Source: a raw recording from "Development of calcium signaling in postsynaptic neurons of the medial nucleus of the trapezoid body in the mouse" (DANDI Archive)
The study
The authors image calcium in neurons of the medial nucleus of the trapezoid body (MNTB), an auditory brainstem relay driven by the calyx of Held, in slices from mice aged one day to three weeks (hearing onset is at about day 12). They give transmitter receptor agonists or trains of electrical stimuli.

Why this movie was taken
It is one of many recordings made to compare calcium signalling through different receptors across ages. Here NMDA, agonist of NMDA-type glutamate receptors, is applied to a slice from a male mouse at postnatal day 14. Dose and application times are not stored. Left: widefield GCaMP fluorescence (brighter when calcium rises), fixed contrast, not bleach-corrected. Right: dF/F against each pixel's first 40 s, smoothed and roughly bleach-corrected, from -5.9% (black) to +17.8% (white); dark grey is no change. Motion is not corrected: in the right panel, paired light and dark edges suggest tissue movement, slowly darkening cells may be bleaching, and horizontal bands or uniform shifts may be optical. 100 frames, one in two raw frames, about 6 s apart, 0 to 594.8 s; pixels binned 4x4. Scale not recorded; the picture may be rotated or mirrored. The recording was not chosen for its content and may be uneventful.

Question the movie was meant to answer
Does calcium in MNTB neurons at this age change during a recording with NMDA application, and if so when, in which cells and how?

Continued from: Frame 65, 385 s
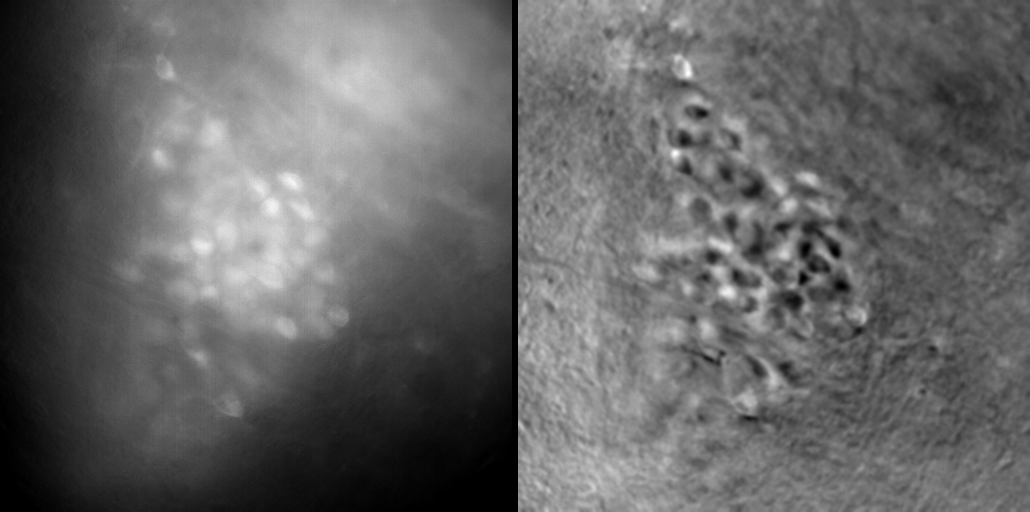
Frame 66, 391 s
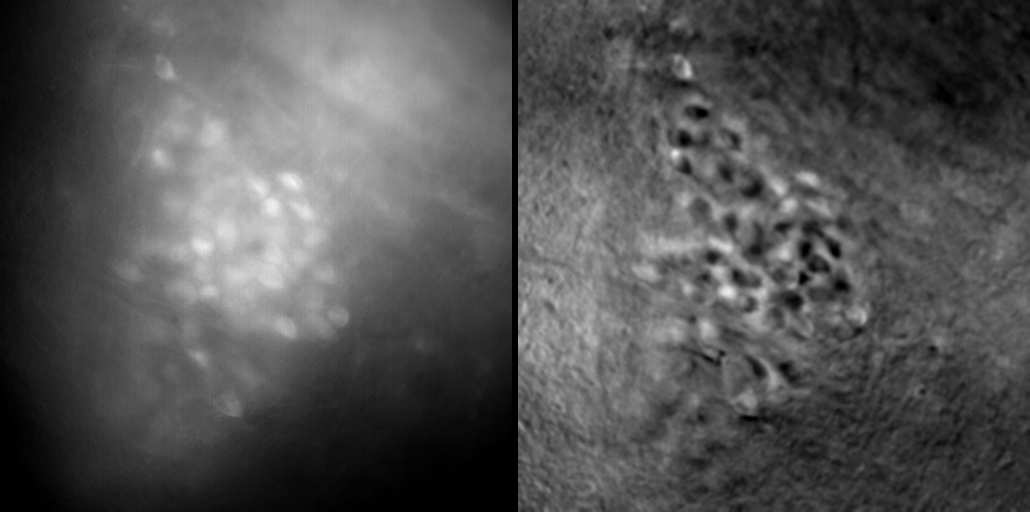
The MNTB neurons do not visibly change between 385 and 391 s: the same somata stay dark, the same few stay light, and the edges on the scattered cells keep their shape and contrast. The only clear difference is a darkening of the tissue toward two opposite margins of the field, which crosses cells and cell-free areas alike within one 6 s step and undoes the lightening seen from about 366 s. It is therefore optical, and not calcium leaving the neuropil.

The steadiness of the somata against this shifting background supports the view that the fast recovery is over and that any calcium still being cleared is changing too slowly to see in one step. The few somata that remain light could hold some residual calcium, but they have been stable alongside the drift edges, so a lasting change in focus is at least as likely.

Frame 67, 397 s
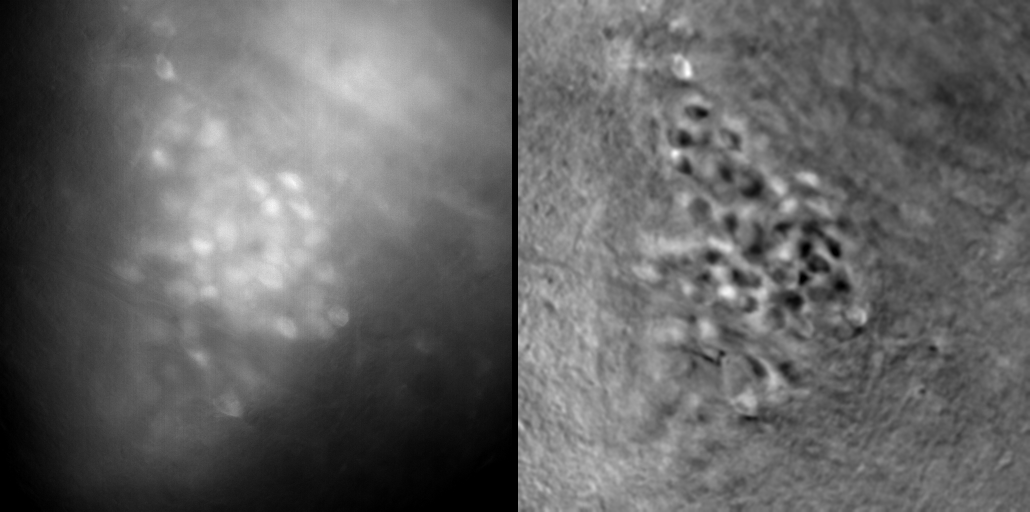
The MNTB neurons show no visible calcium change between 391 and 397 s. The darkest somata in the cluster stay dark, the few light ones stay light, and the scattered cells keep the same edges. Only the tissue toward the two opposite margins changes, lightening back within one 6 s step across cell-free areas as well as around faint cells. This undoes the darkening seen at 391 s, so it is optical and not renewed neuropil activity.

The neurons therefore remain in the quiet, late phase after the NMDA response, with any residual entry probably matched by pumps and exchangers. The dark somata hold their contrast with neighbouring tissue while the background swings both ways, so their darkness is local to the cells. Bleaching, a lasting focus shift or, as a guess, GCaMP dilution by swelling would all fit better than calcium held below rest.

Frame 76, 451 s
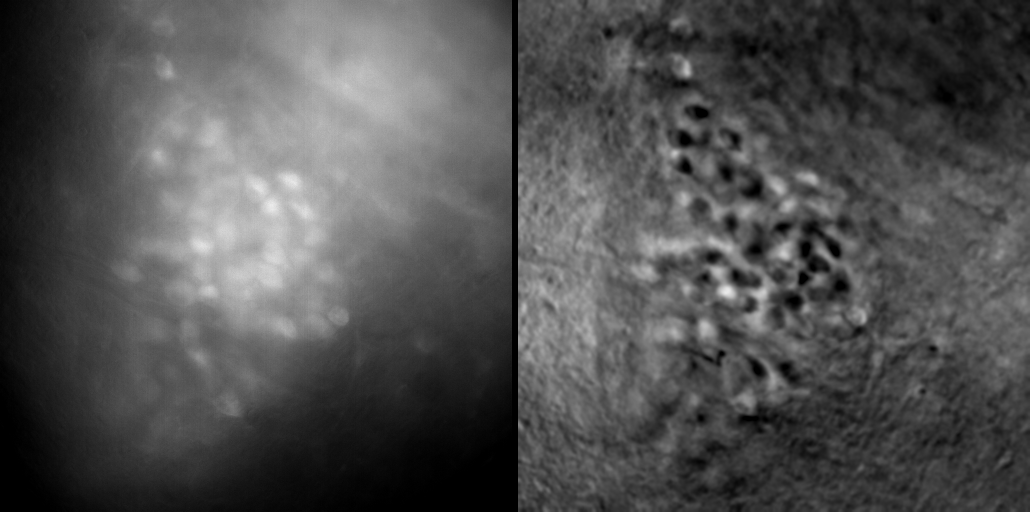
The MNTB neurons stay in their late phase from 397 to 451 s, with no soma refilling and no new cell responding, but they are not quite steady. The tracked cluster somata all lose a little more signal, about 2% on average, and by the end of the interval their mean is close to the level just before the response. The darkest somata deepen by a similar amount and some now lie below their starting level, while the lightest cells hold nearly steady. At 451 s the tissue toward two opposite margins darkens within one 6 s step, across cells and cell-free areas alike. This repeats the optical swing of 391 s and is not a fall in neuropil calcium.

The loss could be the end of slow calcium clearance, but focus explains part of it: original somata have blurred and other cells have come into view. Dark and light cells that diverge in this way fit a moving focal plane better than bleaching, which should dim both. Residual calcium in the light cells should have faded, so focus or position probably accounts for them too. More than four minutes after onset, I see no delayed rise of the kind that accompanies excitotoxic calcium overload in other neurons. These cells have probably regained calcium control, although their true resting level is hidden.

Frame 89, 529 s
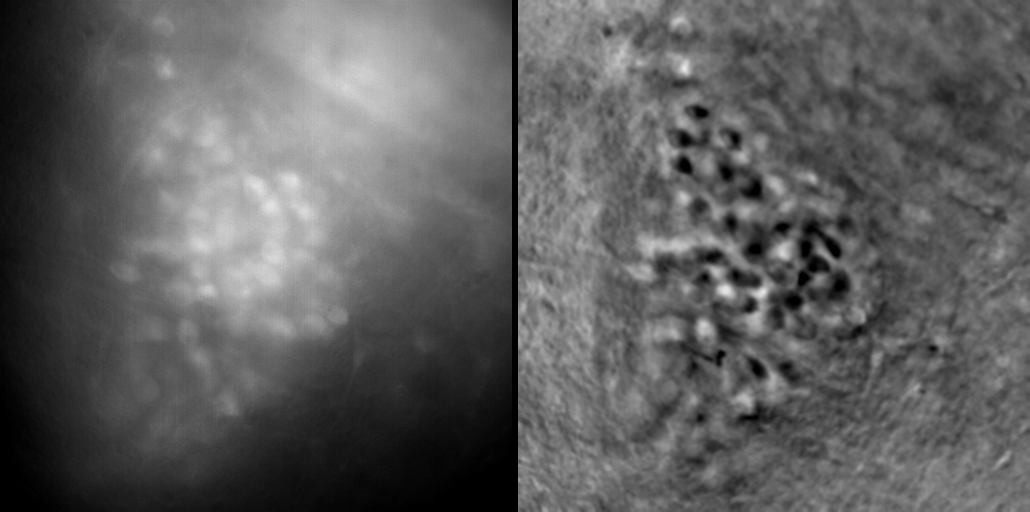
The MNTB neurons stay in their quiet late phase through 529 s, with no soma refilling and no new responder nearly six minutes after the rise began. The slow decline has almost ended: the cluster somata average close to their pre-response level and fall by less than 1% over this interval. The dark somata keep their places and deepen only slightly, and in the raw fluorescence the brightest somata look a little dimmer and softer, as continuing slow focus drift would produce. The surrounding haze has not dimmed with them, which speaks against bleaching as the main cause. The tissue toward the margins lightens by 457 s, dips again at 511 to 517 s and recovers by 523 s across cells and cell-free areas alike, so these swings remain optical.

A few light somata fade, and one of the scattered neurons that led the response loses the last of its bright rim. Clearance of residual calcium is possible, but a small focus shift is likelier, because most other light cells hold steady and a thin process outside the cluster sharpens slightly. The neurons probably still control their calcium, with no sign of a delayed overload, although their true resting level remains hidden.

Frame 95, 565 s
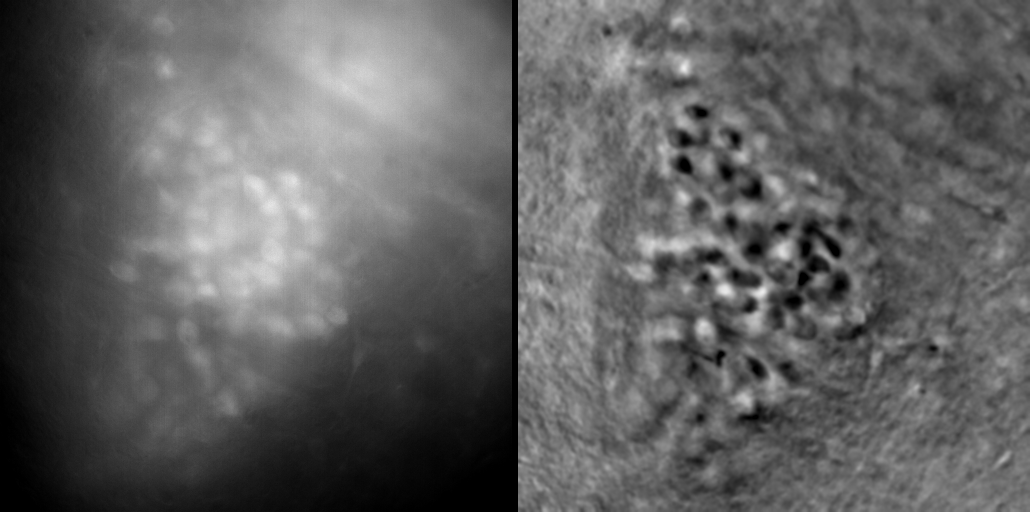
The MNTB neurons do not visibly change between 529 and 565 s. No soma refills or newly responds, and the dark and light cluster cells and the edged scattered cells keep their contrast. Only the background flickers slightly, across cells and cell-free tissue alike. More than six minutes after the rise began, the neurons show neither a second response nor a delayed overload, so extrusion probably balances whatever calcium still enters.

This steadiness also bears on the dark somata. They deepened until about 475 s and have barely changed since. If bleaching were their main cause, they should keep darkening under continued illumination, and the haze around them should dim too, which it does not. A lasting shift in focus or position is therefore more likely than bleaching, with persistent swelling that diluted GCaMP as a further guess. The stable light somata fit the same lasting shift better than trapped calcium, but the true resting level stays hidden.

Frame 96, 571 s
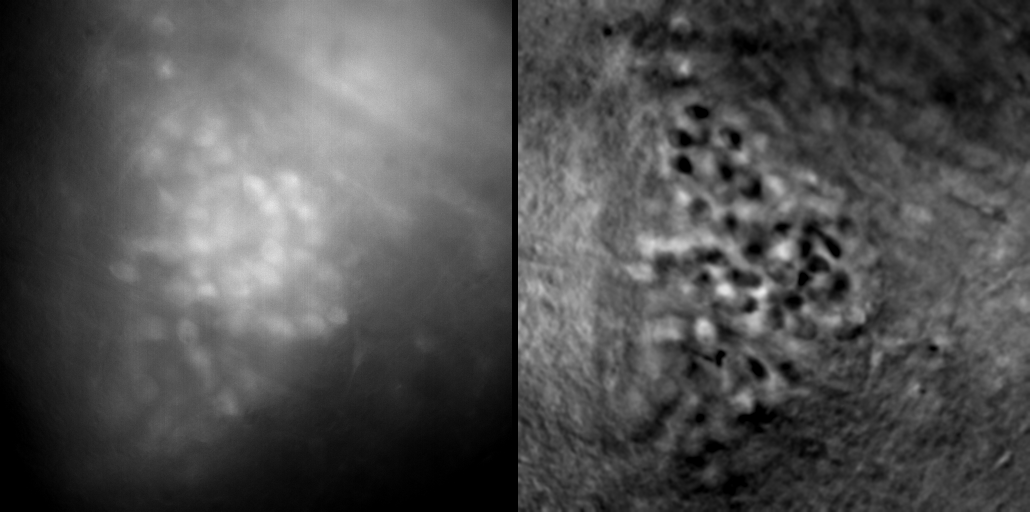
The MNTB neurons show no visible calcium change between 565 and 571 s. The dark cluster somata, the light ones among them and the edged scattered cells all keep their shape and their contrast with neighbouring tissue. Only the tissue toward two opposite margins darkens, within one 6 s step and across cell-free areas as well as around faint cells. This repeats the swings of 391 and 451 s, so it is optical and not calcium leaving the neuropil.

The neurons therefore remain in the late phase after the NMDA response, more than six minutes after onset, with any remaining entry probably balanced by pumps and exchangers. One more unchanged step adds little about why some somata sit darker than at the start; a lasting focus shift, earlier bleaching or, as a guess, swelling all remain possible, and the true resting calcium stays hidden.

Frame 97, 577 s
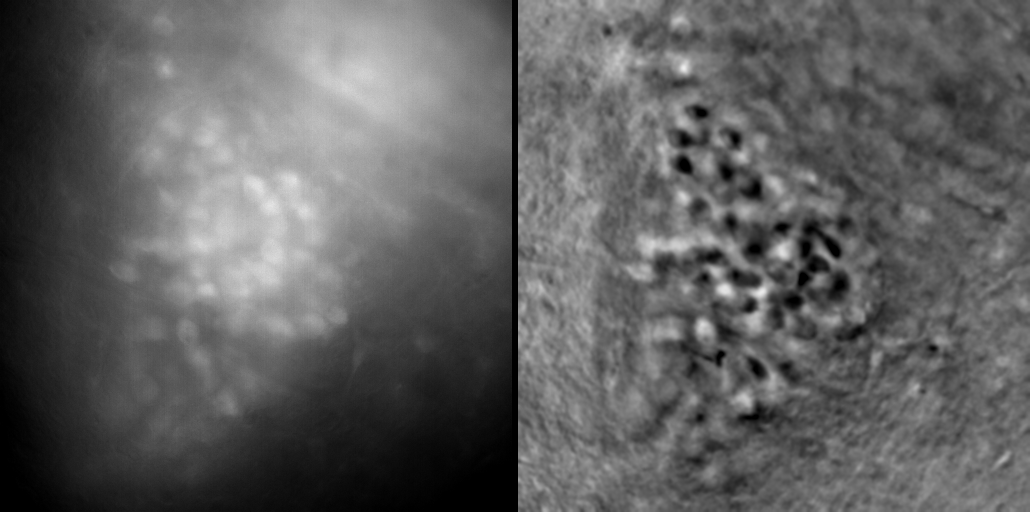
The MNTB neurons show no visible calcium change between 571 and 577 s. The dark cluster somata, the light ones among them and the edged scattered cells keep their shape and fill. Only the tissue toward the two opposite margins lightens, within one 6 s step and across cell-free areas as well as around faint cells. This undoes the darkening at 571 s, as happened after 391 s, so it is optical and not renewed neuropil activity.

The neurons therefore remain in the late phase after the NMDA response, about six and a half minutes after onset, with no second rise and no delayed overload. Pumps and exchangers probably still balance whatever calcium enters. Because the dark somata stay dark while the background lightens around them, their darkness belongs to the cells or their focus, but this step cannot separate a lasting focus shift, earlier bleaching or, as a guess, swelling.

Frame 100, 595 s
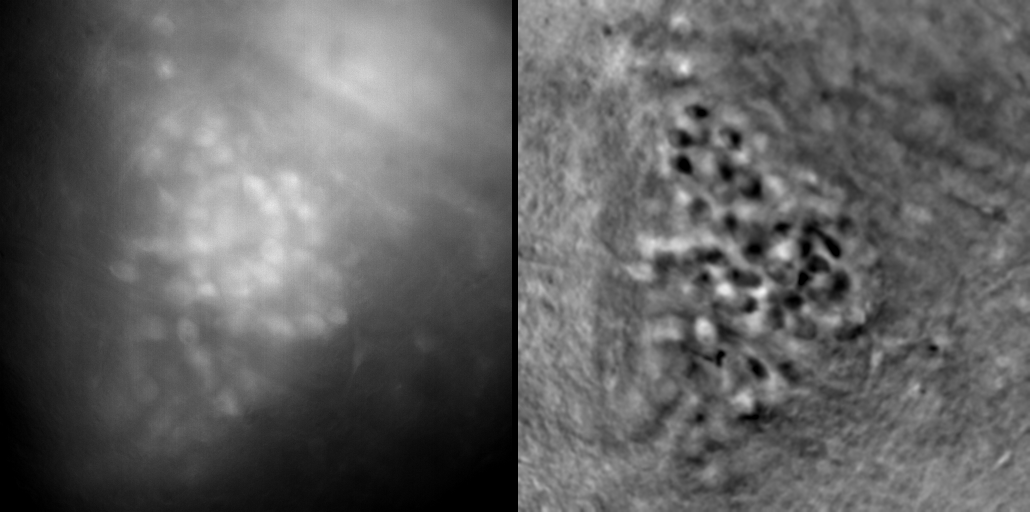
The MNTB neurons end the recording in the same quiet state, with no visible calcium change between 577 and 595 s. The dark somata, the light ones among them and the edged scattered cells keep their contrast, and the surrounding tissue flickers only slightly.

Over the whole movie, these P14 neurons show one clear calcium response. It begins at about 170 to 180 s, crosses the cluster from one flank to the other, peaks at about 210 to 216 s without a lasting plateau, falls quickly until about 258 s and then slowly, with more than a third of the peak left at 330 s and little by about 450 s. If NMDA caused it, enough receptor function remains two days after hearing onset to raise somatic calcium, probably with help from voltage-gated channels. The frames cannot divide the entry between these routes, or exclude glutamate from excited neighbours. About seven minutes after onset there is no second rise or delayed overload, so clearance probably keeps up with entry, although the drift in focus still hides whether every neuron regained its resting calcium.

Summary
MNTB principal neurons relay sound timing: each normally receives one giant calyx of Held, whose glutamate opens AMPA receptors and calcium-permeable NMDA receptors. Magnesium blocks NMDA receptors near rest, so bath NMDA probably has to depolarise cells before much calcium enters, with voltage-gated channels then adding to it.

The neurons showed no clear calcium change through 162 s, although the tissue was already drifting slowly. Calcium rose first in tissue beside the cluster (168–180 s, peak about 186 s), then in scattered neurons and the near cluster flank (180–186 s), across most of the cluster by 198 s, and in tissue beyond it until about 222 s. Cluster somata peaked at 210–216 s, about 12% above their level just before the response, fell quickly to about 7% by 258 s and then slowly, to about 5% at 330 s and close to the pre-response level by about 450 s. By 451 s, original somata had blurred and other cells had come into view, so a shift in focal plane probably accounts for part of the later loss and for the dark somata. No second rise appeared through 595 s.

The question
The movie answers this partly. Somatic calcium clearly rises once, beginning at about 168–180 s. The 180–216 s frames show whole somata filling in the scattered group and across the cluster; all 42 tracked somata gain roughly 8–16%, with out-of-focus haze adding to each. They differ mainly in timing and size. At 186 s two spindle-shaped neurons are among the strongest. There is no real plateau: the signal climbs to 210–216 s and then declines.

NMDA is the likely cause, and two of the other P14 NMDA recordings in this dataset also show responses crossing the tissue. Without application times or a receptor blocker this is unproven. Recovery is less certain: comparing 252 s with 451 s shows that different cells are in focus, so neither recovery time nor final calcium level can be read cell by cell. One recording cannot show an age effect.

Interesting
1. The response crossed the field as a front, taking about 30 s: tissue on one side rose and faded first, the cluster followed, and tissue on the other side rose last. Because one side fell while the other rose, I am confident that this was not an optical shift. The cause is unsure: an arriving drug front, activity spreading between cells, or a slow depolarising wave. Some of the smooth tissue signal may be flavoprotein autofluorescence (PMC4525056). Reversing the bath flow, adding tetrodotoxin and AMPA-receptor blockers, and imaging slices without GCaMP would test these.

2. Recruitment was uneven in time and size: some scattered neurons filled early and strongly, and far-flank somata rose last. Somata that looked dark during the response had been darkened by drift beforehand and also gained signal, so I see no clear non-responders. NMDA receptor number or potassium-channel strength may differ between cells, but position along the front, depth, indicator level and focus may explain the variation. My confidence in a true cell difference is low. Motion-corrected volumetric imaging with patch recording of NMDA currents could separate these.

3. The tissue changed position or focus lastingly. NMDA-driven swelling is possible, but the drift began before the calcium rise, and similar focus loss appears in other recordings from this dataset, including one with AMPA, so slow mechanical drift is likelier; an effect of agonists in general is not excluded. Vehicle controls, NMDA-receptor block and a calcium-independent structural marker imaged in depth would distinguish swelling from mechanical drift.

